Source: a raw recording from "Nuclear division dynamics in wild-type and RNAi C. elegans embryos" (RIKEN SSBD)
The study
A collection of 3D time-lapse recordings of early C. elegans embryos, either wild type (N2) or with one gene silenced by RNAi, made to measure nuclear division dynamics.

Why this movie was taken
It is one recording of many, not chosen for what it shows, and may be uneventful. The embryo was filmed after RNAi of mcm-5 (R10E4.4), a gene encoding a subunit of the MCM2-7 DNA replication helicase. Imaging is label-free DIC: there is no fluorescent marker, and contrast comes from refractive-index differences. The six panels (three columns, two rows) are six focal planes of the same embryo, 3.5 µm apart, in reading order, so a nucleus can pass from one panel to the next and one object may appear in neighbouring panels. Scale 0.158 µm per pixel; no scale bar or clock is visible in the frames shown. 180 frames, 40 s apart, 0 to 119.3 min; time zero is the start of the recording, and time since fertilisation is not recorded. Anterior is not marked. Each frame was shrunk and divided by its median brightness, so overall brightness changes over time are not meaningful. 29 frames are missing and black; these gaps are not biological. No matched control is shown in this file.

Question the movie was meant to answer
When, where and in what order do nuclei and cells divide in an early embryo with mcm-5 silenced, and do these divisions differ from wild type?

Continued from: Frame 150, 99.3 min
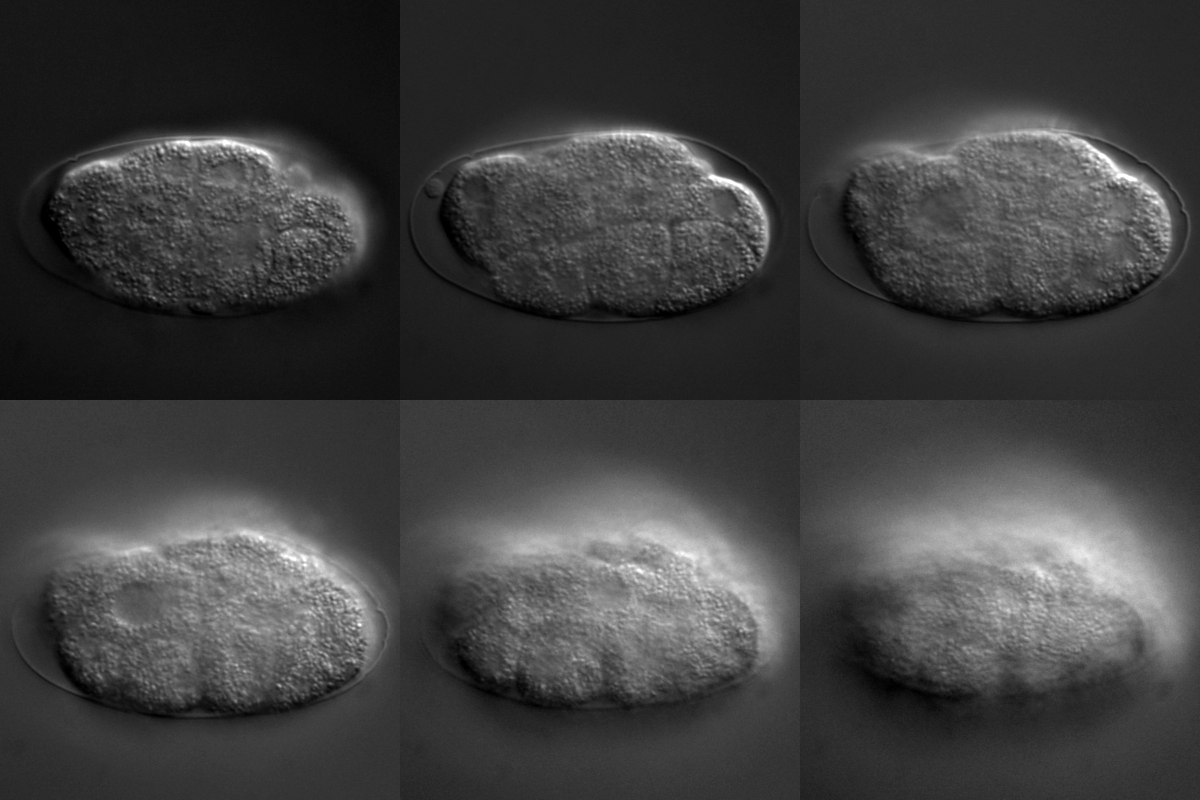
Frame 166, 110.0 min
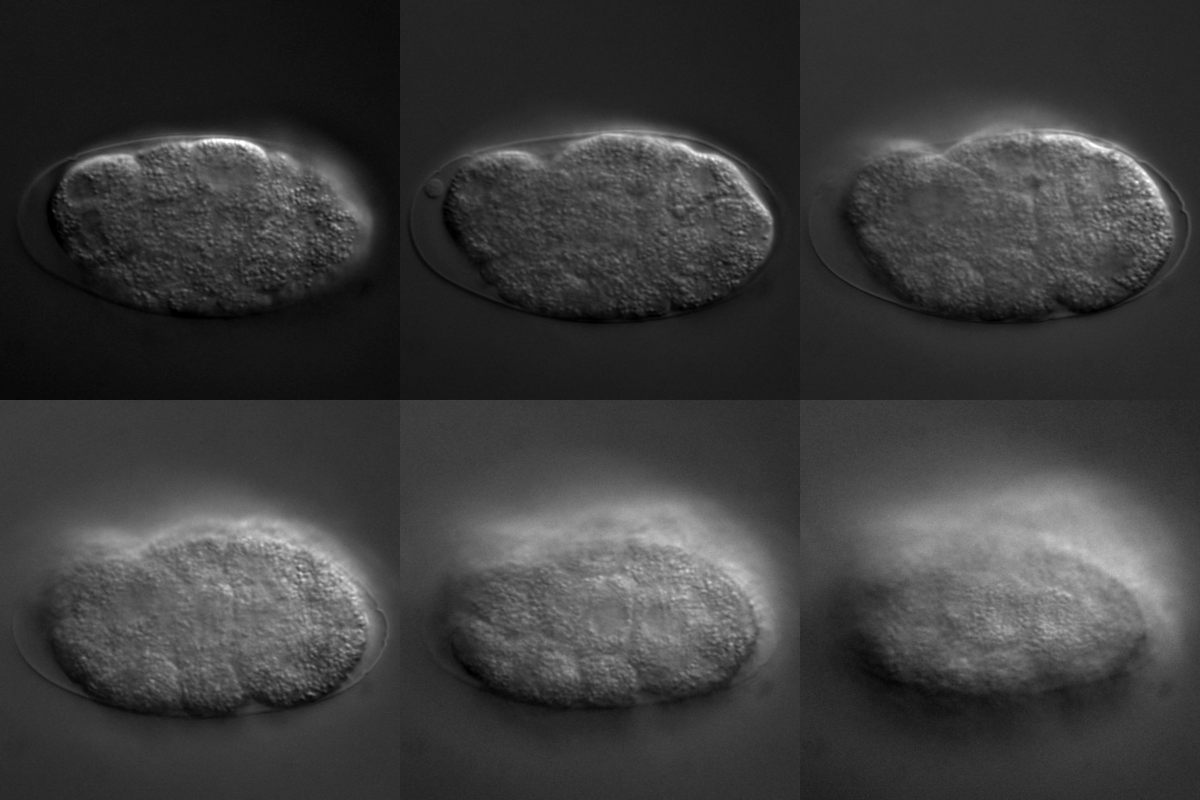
The embryo passes through another cleavage wave, but its regions are now more out of step. Between 101.3 and 104.6 min the lower-flank notch deepens and a rounded lower anterior lobe stands out at depth, roughly 18-20 min after the last wave. The posterior pole is cleft by 102.6 min, so the earlier posterior lag is no longer clear. Yet the large anterior nucleus stays intact through 102.6 min and loses its round outline only by about 104-106 min, probably entering mitosis after neighbouring regions have begun furrowing. Checkpoint delay or unequal nuclear content could cause this.

Partitioning remains selective. The lower posterior lobe stays outlined in a shallow plane to 104.6 min; by 110.0 min the posterior step has smoothed and most of that boundary can no longer be followed, though an upper arc remains. A mid-embryo transverse boundary, distinct by 104.6 min, persists across several planes. Clear oval areas flank it at depth, possibly re-formed sister nuclei. Small lobes along the lower flank and a small outlined anterior compartment suggest some late or surviving furrows.

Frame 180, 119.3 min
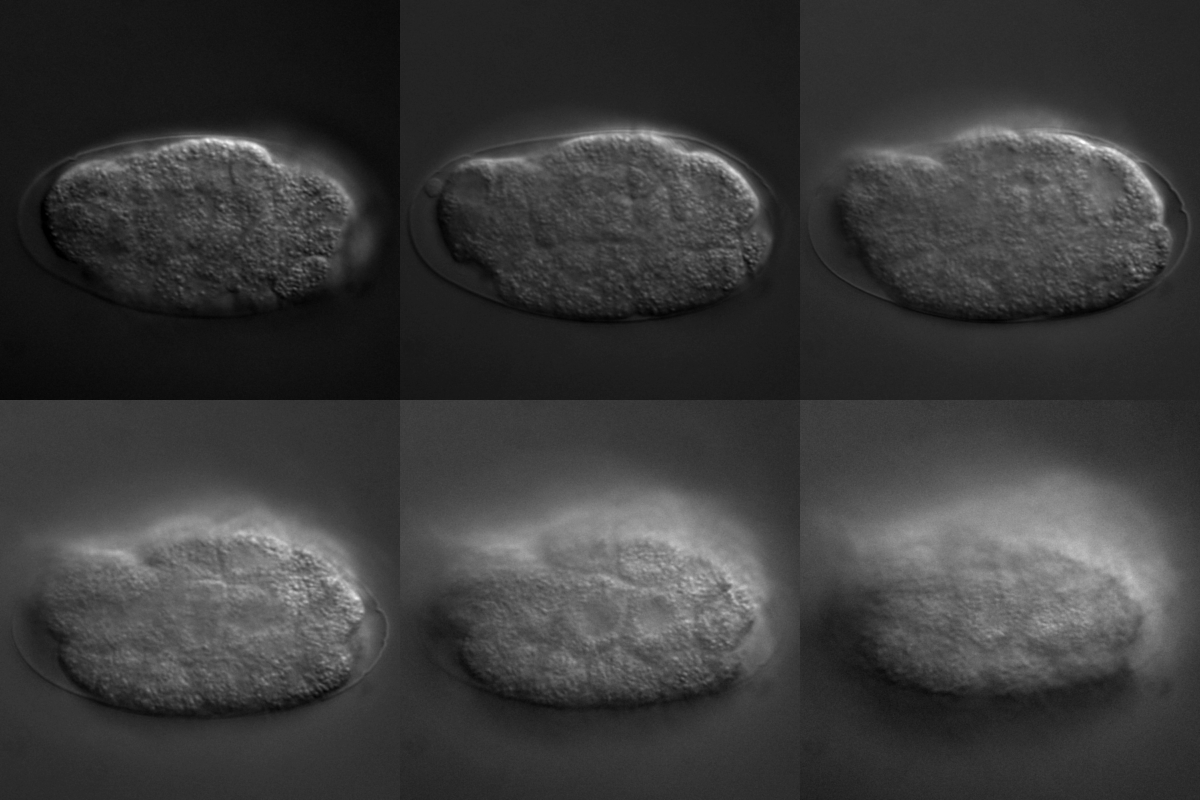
The embryo finishes a late local contraction and settles mostly into interphase, with nuclei rebuilding beside unstable partitions. At 111.3 min a deep cleft sets off the upper anterior lobe across several planes, about 7-10 min after the last wave began, supporting local asynchrony. It relaxes to a shallow step by 114.6 min. A lower posterior lobe is also outlined at 114.6 min but largely loses its boundary by 116-118 min, while the lower-flank notch smooths. The posterior pole stays uneven from about 112 min, with small bulges that are probably cortical blebs; one at 118.0 min has mostly subsided in the middle planes by 119.3 min, but a blurred one remains at the shallowest level.

The two clear ovals flanking the mid-embryo boundary become round, distinct nuclei by 114.6 min and stay intact, supporting their identity as nuclei, perhaps sisters. Some neighbouring boundaries also persist or sharpen by 119.3 min. Cell-cycle oscillation and nuclear-envelope assembly therefore continue to the end, whereas partitioning and synchrony have deteriorated. Under-replicated, bridging DNA after mcm-5 RNAi remains a plausible cause, but needs a chromatin marker.

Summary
The one-cell embryo polarises, brings its pronuclei together by about 6 min, centres them and enters mitosis by 11.3 min. By 16 min it has cleaved unequally into AB and P1, so cortical polarity and spindle forces work. Neither daughter builds crisp, round nuclei, and clear patches face each other across their boundary, yet AB organises for mitosis by 28 min and furrows at 29.3-30.7 min; P1 follows at about 37.3 min. By 40.7 min most boundaries in the anterior and middle have faded, including the older AB-P1 boundary. Further contraction and cleavage waves come near 46, 64, 82 and 103 min. Some furrows regress, but others persist, including a deep lower anterior partition from 46 to 71 min and a posterior one after 85 min. Distinct nuclei appear from about 49 min, and several are intact in the partly partitioned embryo at 119.3 min.

A cell-cycle oscillator thus seems to keep driving contraction and nuclear assembly, while partitioning is incomplete and regions drift out of step. Under-replicated DNA bridging the furrows would explain much of this, as after MCM-7 depletion (PMC4521082), but chromatin was never visible.

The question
The movie answers partly. The first three divisions are clear: the zygote by 16.0 min, AB by 30.7 min and P1 at 37.3-39.3 min. The order is normal, but P1 lags AB by about 7 min, against 2-3 min in two wild-type recordings of the same dataset and 7-8 min in a second mcm-5 embryo. AB's cycle of about 15 min is near the wild-type 14-15 min. The P lineage may lag further: a posterior cell, probably P2, cleaves about 32 min after P1, against about 22 min in one wild type. Other abnormal features are poor nuclei at 18.7-28.0 min, where wild-type daughters have round ones, fading boundaries by 40.7 min, and selective furrow regression afterwards. Wild-type embryos of similar age have many separate cells, each with a round nucleus. Later nuclear divisions cannot be ordered reliably because compartments merge or contacts tilt out of view, DNA is invisible and frames are missing. The P1 lag and poor nuclei fit an mcm-5 effect, but so few embryos cannot prove it.

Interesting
1. The older AB-P1 boundary fades along with the recent AB furrow by 40.7 min. A bridge may have kept the first abscission incomplete, so both partitions reopened; membrane rupture or light damage could also do this, and the second mcm-5 embryo keeps four outlined cells at this stage. Confidence is moderate that cells partly merged, low on cause. Film a membrane marker with histone-mCherry, at low light.

2. Waves recur about every 16-20 min, yet P1 is delayed, and single anterior nuclei outlast the start of furrowing elsewhere (77-86 and 102.6 min). Full MCM-7 depletion causes little delay, probably because too few forks form to signal the checkpoint, whereas partial depletion lengthens the cycle (PMC4521082); replication stress delays P1 more than AB (PMC5058509). This embryo could be partly depleted, with cells differing in checkpoint response. Confidence is moderate for the rhythm and P1 delay, low for the explanation. Follow nuclear-envelope breakdown in mcm-5 embryos with and without chk-1.

3. Nuclei re-form poorly after the first division but distinctly later. Chromatin may be unevenly shared, or may accumulate in merged compartments until it supports larger nuclei. Confidence is moderate for the change, low for cause. Measure histone and lamin signals together, and test rescue with RNAi-resistant mcm-5.

